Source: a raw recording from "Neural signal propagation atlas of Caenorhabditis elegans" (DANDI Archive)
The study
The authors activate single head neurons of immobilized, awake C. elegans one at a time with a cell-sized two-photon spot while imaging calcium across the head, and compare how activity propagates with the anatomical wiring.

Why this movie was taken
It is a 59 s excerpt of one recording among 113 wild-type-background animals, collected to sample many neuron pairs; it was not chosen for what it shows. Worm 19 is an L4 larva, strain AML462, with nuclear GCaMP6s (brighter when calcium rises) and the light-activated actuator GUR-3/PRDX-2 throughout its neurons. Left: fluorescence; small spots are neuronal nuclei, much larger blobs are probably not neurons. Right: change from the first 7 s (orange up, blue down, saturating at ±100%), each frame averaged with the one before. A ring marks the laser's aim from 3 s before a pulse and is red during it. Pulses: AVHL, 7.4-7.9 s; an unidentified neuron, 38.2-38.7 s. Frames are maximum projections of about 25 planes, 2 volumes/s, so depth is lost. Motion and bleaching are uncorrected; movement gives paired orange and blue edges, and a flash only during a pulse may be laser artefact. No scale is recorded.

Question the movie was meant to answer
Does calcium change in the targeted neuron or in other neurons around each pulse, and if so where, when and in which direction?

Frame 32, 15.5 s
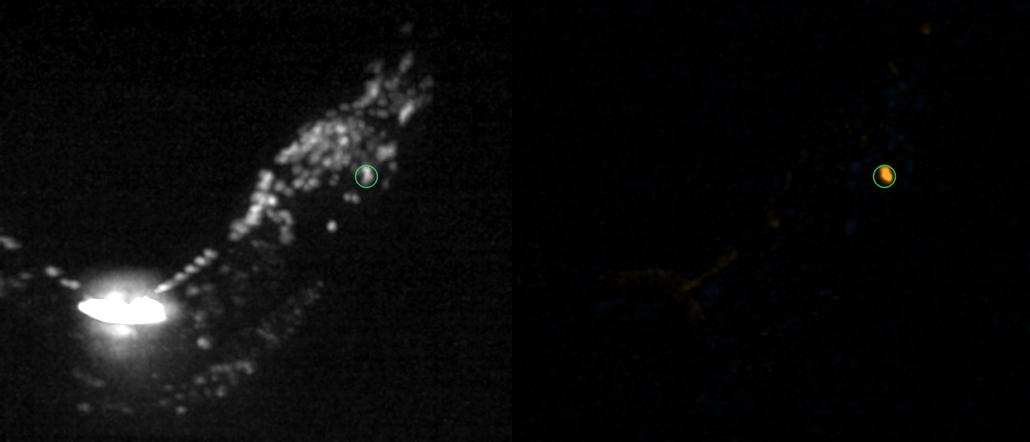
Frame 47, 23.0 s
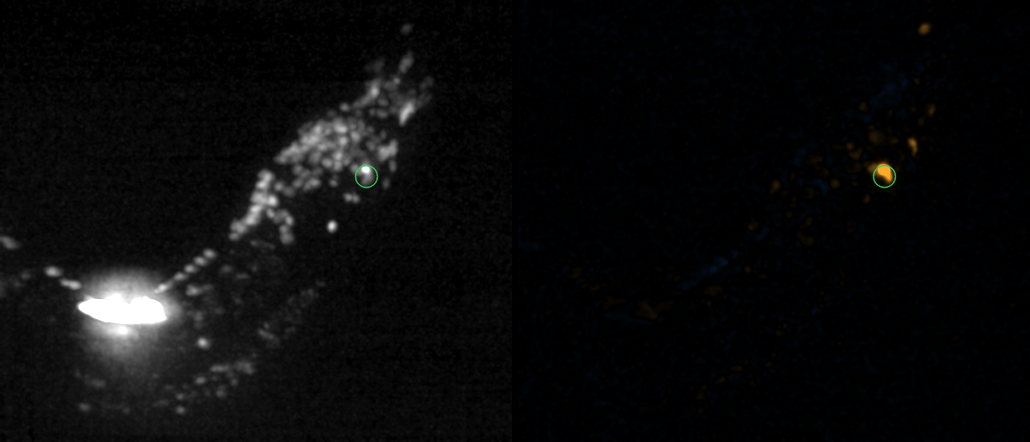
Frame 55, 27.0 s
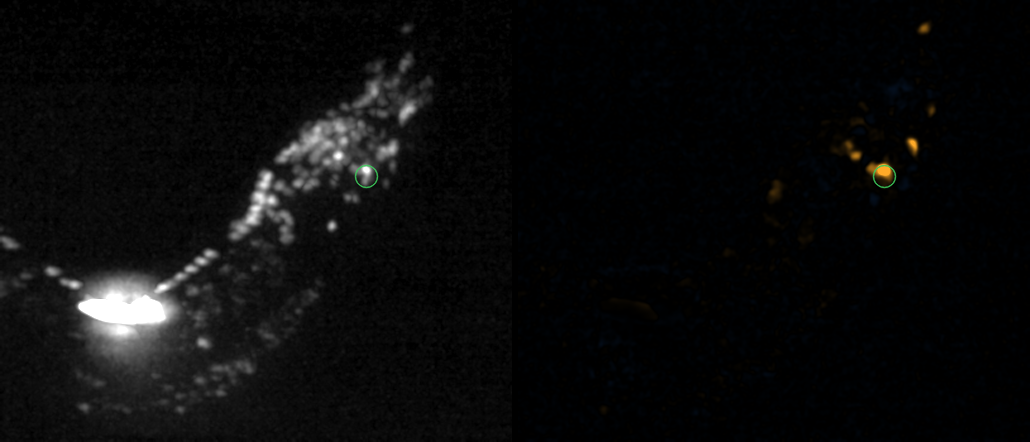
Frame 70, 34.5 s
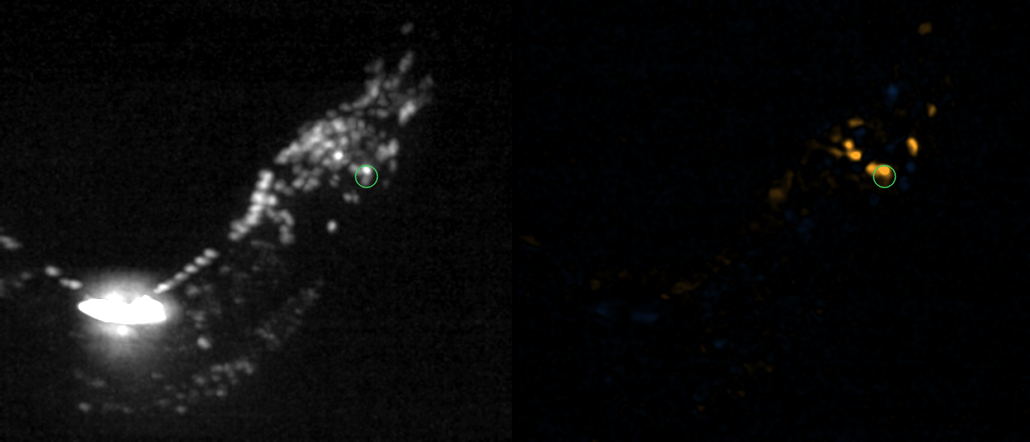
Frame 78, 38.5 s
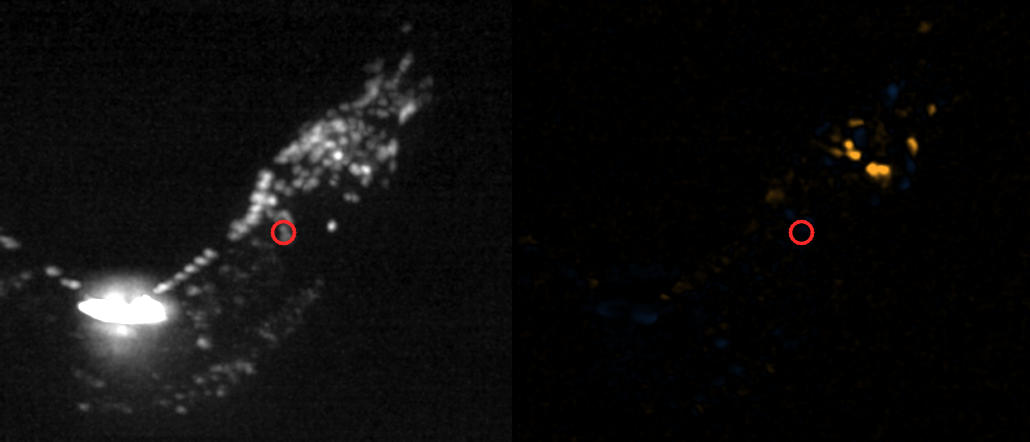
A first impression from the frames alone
Two adjacent cells start together after one pulse, then one recovers and the other stays on. Both sources begin a GCaMP6s rise at about 11 s. The source near the aim point peaks at about 15-16 s and is back at rest by about 44-45 s. The compact nucleus reaches the top of the map's range by about 16-17 s and is still raised at 59 s. A single half-second pulse therefore leaves one cell transient and its neighbour persistently active for over 45 s. Possible causes are a graded calcium plateau in one cell, different GUR-3/PRDX-2 levels with both cells hit, or a directly driven cell handing over to a partner that latches. AVJ lies almost exactly beside AVH, so it is a candidate partner. A latching state triggered by a brief input would matter for reading propagation maps, because later pulses in the recording start from a changed state.

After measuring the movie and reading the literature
Neighbouring neurons rise together, then part ways
After one half-second laser pulse in one worm, two touching neurons began to brighten at nearly the same moment, but one was back at rest by about 44 seconds into the recording while the other stayed bright, slowly dimming, to its end at 59 seconds.

This is one event in one worm, and none of five other movies shows the same thing. The tests that would settle its cause, namely single-plane traces, pulse-free and actuator-free recordings, repeated AVH stimulation and identities for both nuclei, cannot be run on these files.

What is seen is sound. After a pulse aimed at the interneuron AVHL, two touching sources brightened. N is a compact nucleus visible at rest; S, very dim at rest, lies one nuclear width away, nearer the aim. Two fixed spots describe the added light much better than one, and lateral drift was at most about 0.4 pixel. Fitted onsets were 10.1 s for N and 10.0 s for S, about 2.5 s after the pulse. The two rose in near-constant proportion until 15.5 s, then parted. S was at rest by 43-45 s. N clipped the display from 16 s and then declined with a time constant near 50 s, keeping 65% of its displayed peak at the end. The first reader's observation therefore holds, but N fades slowly; the saturating colour map hides this.

The movie is a maximum projection with clipping and a 59 s excerpt. In simulation these would make a constant S read up to about 30% low, so the later N-to-S ratios are inflated, but S would not fall to rest. A shift in depth could not be measured.

The cause is untested. A pulse flash brightest between the cells favours light reaching both, but it was absent at N's centre, which favours rapid recruitment of N by S. Several measurements weaken the direct-light reading. A dim source about 150 pixels away also began at 11.0 s. N had a brief unshared bump at 8.5-9 s. Six of eight later-rising sources also kept over half of their peak, so N's long course may reflect a wider change of state rather than a property of N. With seven seconds of baseline, chance is not excluded. AVH and AVJ bodies nearly coincide, so AVJL is a guess for one source.

Long and short responses in one recording occur in two of five other movies, VB2 and IL1VR, but not as adjacent cells with matched onset; at the RMDL site both adjacent sources recovered.

The source paper, the nearest known work, reports variable response shapes and says most, not all, close neighbours stay silent; its map averages 30 s windows. I did not find this case in the passages read. What remains is one example of a known kind, useful as a caution about neighbour activation and carry-over into the next pulse.

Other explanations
1) One cell was hit and recruited its neighbour quickly: about 33%. For: equal onset; flash on S but not on N's centre; a distant source starts at the same time, so fast spread is possible. Against: 2 Hz sampling shows no delay, and no source opened confirms an AVH-AVJ junction.

2) N's long phase, or its whole rise, belongs to a wider or spontaneous change of state: about 22%. For: 6 of 8 later risers also persist; a distant source co-starts; only 7 s of baseline and no pulse-free control. Against: N rises about 11 s before those 8.

3) One nucleus split by depth drift, projection or display: about 4%. Against: N is separate at rest, two spots fit better, drift is small, and the simulated projection lowers a constant S by only about 30%, not to zero. Depth shift itself was not measurable.

4) Laser artefact: about 2%. The flash lasts about one frame and the lasting rise starts about 2 s later.

5) A true latch in N: about 4%. Against: N declines with a time constant near 50 s.

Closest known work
Nearest: PMC10632145 (opened in passages). Same assay, reporting variable response shape and mostly silent neighbours. What is left as new is one described example of adjacent cells with a shared onset and unequal duration at an AVH site.
PMC11228852, TWISP strain (opened, one section and keyword search): same actuator; the parts read give behaviour and health, no decay times.
PMC8479555 (opened): AVH and AVJ have almost identical cell-body positions; makes AVJ a candidate neighbour only, no activity data.
PMC8139836 (opened in passages): motor feedback sustains AIY activity; persistent activity in another cell by another route.
PMC10980225 (opened in passages): notes bistable and graded C. elegans neurons and models AVA, AIY, RIM and others; AVH absent from the passages returned.
PMC9521893 (opened in passages): GUR-3 and PRDX-2 in I2; no matching kinetics found.

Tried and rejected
Single drifting nucleus (two-spot fit and drift). Maximum projection or clipping as the cause of S's fall (simulation: under-reads S by up to about 30%). Flash as the response. Strict latch (N decays). Visible hand-over delay from S to N (onsets equal within error). Claim that only the target site started early: narrowed, because a dim distant source also starts at 11.0 s. Claim that N's persistence is unusual: withdrawn, 6 of 8 later risers persist. N's true peak and early decay cannot be measured because the display clips. The aim ring covers part of N until about 35 s; its pixels were masked. Searches on AVH/AVJ activity, plateaus and GUR-3 kinetics found no matching case.

